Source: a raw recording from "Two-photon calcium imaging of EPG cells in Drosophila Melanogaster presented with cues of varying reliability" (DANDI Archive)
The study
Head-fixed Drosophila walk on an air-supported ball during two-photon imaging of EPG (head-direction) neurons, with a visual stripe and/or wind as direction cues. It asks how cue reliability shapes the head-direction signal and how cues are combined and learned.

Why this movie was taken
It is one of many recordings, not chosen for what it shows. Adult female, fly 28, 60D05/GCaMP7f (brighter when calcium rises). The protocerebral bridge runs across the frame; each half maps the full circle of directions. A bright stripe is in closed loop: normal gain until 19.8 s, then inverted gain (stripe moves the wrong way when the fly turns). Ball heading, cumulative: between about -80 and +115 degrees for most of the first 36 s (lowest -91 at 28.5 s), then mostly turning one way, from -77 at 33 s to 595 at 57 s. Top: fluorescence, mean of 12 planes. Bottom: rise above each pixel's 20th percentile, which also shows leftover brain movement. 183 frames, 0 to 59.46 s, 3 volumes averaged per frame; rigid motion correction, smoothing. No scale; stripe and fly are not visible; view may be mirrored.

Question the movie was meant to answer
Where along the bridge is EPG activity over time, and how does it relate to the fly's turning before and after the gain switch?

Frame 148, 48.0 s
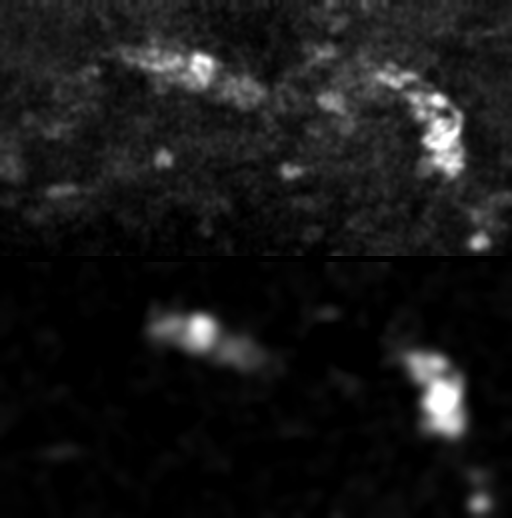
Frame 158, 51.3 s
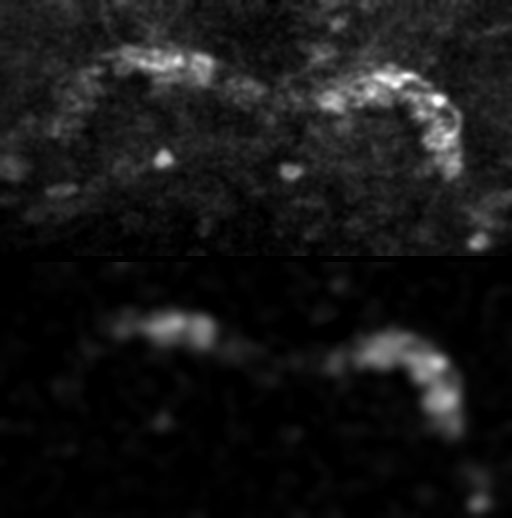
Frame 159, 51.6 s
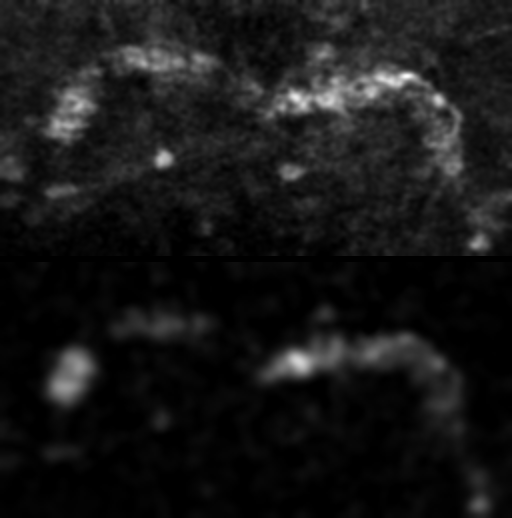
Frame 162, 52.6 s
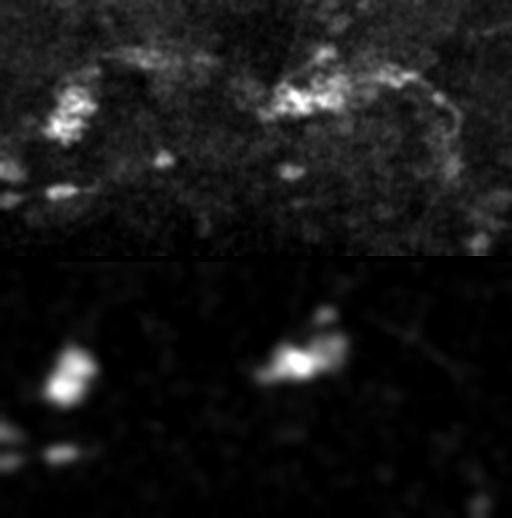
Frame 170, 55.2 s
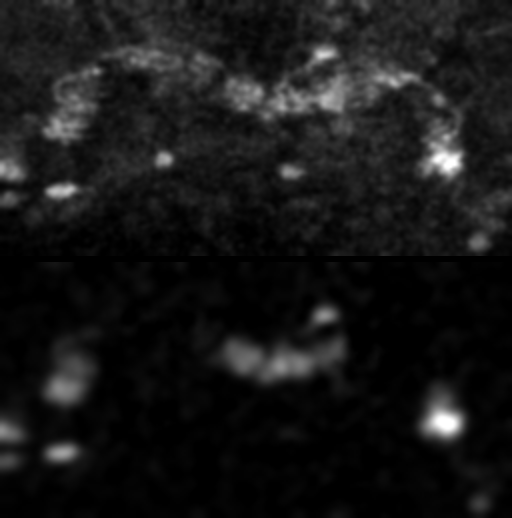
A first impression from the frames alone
The EPG bump makes a catch-up sweep of about 200 degrees during a turn of only 84 degrees. Seen: activity is still outer and arch-centred at 51.3 s, has crossed more than three glomeruli by 51.6 s, and is compact at the new place by 52.6 s. Heading gained only 84 degrees from 51.0 to 52.5 s. Before this the bump had lagged the fly for many seconds. Established: a path-integrating ring should move roughly in proportion to turning. Inference: the compass let error build up and then corrected much of it in one fast event that passed through intermediate positions in the brighter half. A visual reset, a release from pinning, or a brief turn missed by the 1.5 s heading samples could each cause this.

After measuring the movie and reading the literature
Fly's compass signal overshoots one recorded turn
Once in a one-minute recording, a fly's brain compass signal swung about 205 degrees within about two-thirds of a second while the fly's net recorded turn over 1.5 s was 84 degrees; why it did so, and whether it corrected an error, could not be tested.

EPG neurons carry a fly's sense of direction as a bump of activity, repeated in the two halves of the protocerebral bridge. The first reader saw the bump move about 200 degrees while the fly turned 84 and read it as the compass catching up. The test that would decide the cause, full-rate ball and stripe traces with unaveraged volumes, cannot be run here.

The movement is real. Four phase estimates give 198-220 degrees forward, the two halves shift together, the image did not move, and cell bodies off the bridge changed with it. It is the only one of 34 usable 1.5 s intervals in this movie to pass a strict mismatch test.

Its path is less certain. Being near 180 degrees, phase alone gives no direction. Frames 158-159 are mainly the old bump fading and the new one rising, with a small excess on the forward route in both halves for all 15 choices of reference frames. One of the four values lies within the null range, and the statistic reached similar one-sided values on the reverse route in frames 157 and 163. A forward sweep is favoured; a jump is not excluded.

Could the processing have produced it? Averaging 12 planes does not move activity between glomeruli. Averaging three volumes (0.33 s) can blur a jump into a two-place mixture, though not by itself into forward-only filling. Heading sampled every 1.5 s can hide a larger turn that partly reversed; the bump stayed still afterwards, but it also ignored other turns. One minute of a 20-minute trial cannot show how common this is.

The catch-up idea is only partly supported. The bump had under-rotated (297 degrees for 534 of turning), and relative to its early inverted-block offset the event recovers about half. Relative to its pre-switch offset it was already near alignment and moved away. The stripe reference is undetermined.

The event is less exceptional than my first fit implied: with all intervals included, gain is 0.67 and residual SD 38 degrees, the event exceeding the line by 149, still the largest. Among five other flies, one (fly 23) has a comparable, borderline overshoot, in normal gain; the other mismatches run against the turn; fly 20 has none. So neither inverted gain nor accumulated error is shown to be needed.

The nearest paper opened is the source, PMC12321575, which says bump dynamics are generally unpredictable early in inverted gain. Cue resets, bump jumps and low gain for slow turns are known. What is left is one well-timed example: a new case of a known kind.

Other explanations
1. A fast real turn hidden between 1.5 s heading samples, about 25%.
FOR: never tested; single intervals hold up to 163 deg.
AGAINST: a 200 deg turn must partly reverse by 52.5 s, while the bump stays within 6-9 deg from 51.95 to 54.2 s; but this bump also ignored other movements (a 75 deg turn at 54 s moved it 22, a 72 deg reverse turn at 21 s moved it +12), so a missed reversal cannot be excluded.

2. Visual reset to the stripe, about 10%.
FOR: cues can reset the bump.
AGAINST: bump and heading move in the same sense through this block (r 0.66). Stripe position unknown.

3. Form, not cause: an abrupt jump (old bump fades, new rises) rather than a sweep, about 30%. Two-place mixtures leave only 4-7% unexplained. The forward excess favours a sweep of about 0.2-0.33 s in a simulation, but that rests on assumed indicator times and templates from this movie. The 20 s movement shows much larger intermediates.

4. Motion, focus, display or path-mapping artefact, <3%.

5. Reverse movement of about 155 deg, about 5%: no reverse excess in frames 158-159; reverse R excess of 0.36 in frame 157 is the one contrary value.

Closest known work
NEAREST: PMC12321575 (source; passages opened). Same task and dataset; unpredictable bump dynamics early in inverted gain. Left as new: one timed example with size, likely path and comparison with the turn.

PMC9286743 (passages opened): a model that cites Seelig & Jayaraman 2015 and Kim 2017; imposed bump shifts flow when small and jump beyond about 90 deg; fly gain is flat at low angular speed. Same: fast relocation, low gain. Differs: stimulation or model.

PMC5440168 (passages opened): drift and larger shifts between bump and heading in darkness; cue jumps reset the bump. Differs: no inverted gain.

PMC10060160 (passages opened): fast and slow head-direction resets after cue shifts in mice. Differs: species, external cue event.

PMC11365315 (passages opened): ring model of self-motion and cue conflict. Model only.

PMC11065082 (search result only): gain recalibration in bump attractors.

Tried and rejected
PCA ring phase: unevenly spaced angles. dF/F-weighted unwrapping: took the event as -153 deg because it is near 180. Stripe-offset test: depends on unknown heading at the switch. First count of other flies: used unwrapped phase, included frames with almost no bump vector and weak cases (fly 24, 108 vs 75 deg); its 3 of 5 is withdrawn in favour of 1 of 5. Events at 11 s (about -200 deg, turn -34) and 20 s (about +177-212 deg, turn +82) are visible movements but fail the strict test: at 20 s the 1.5 s sample shows +133 against +82, and neither is listed as passing in a check. Angular speed of 600-1000 deg/s from the simulation is not used as proof. Searches for spontaneous bump jumps in inverted gain found no direct match.

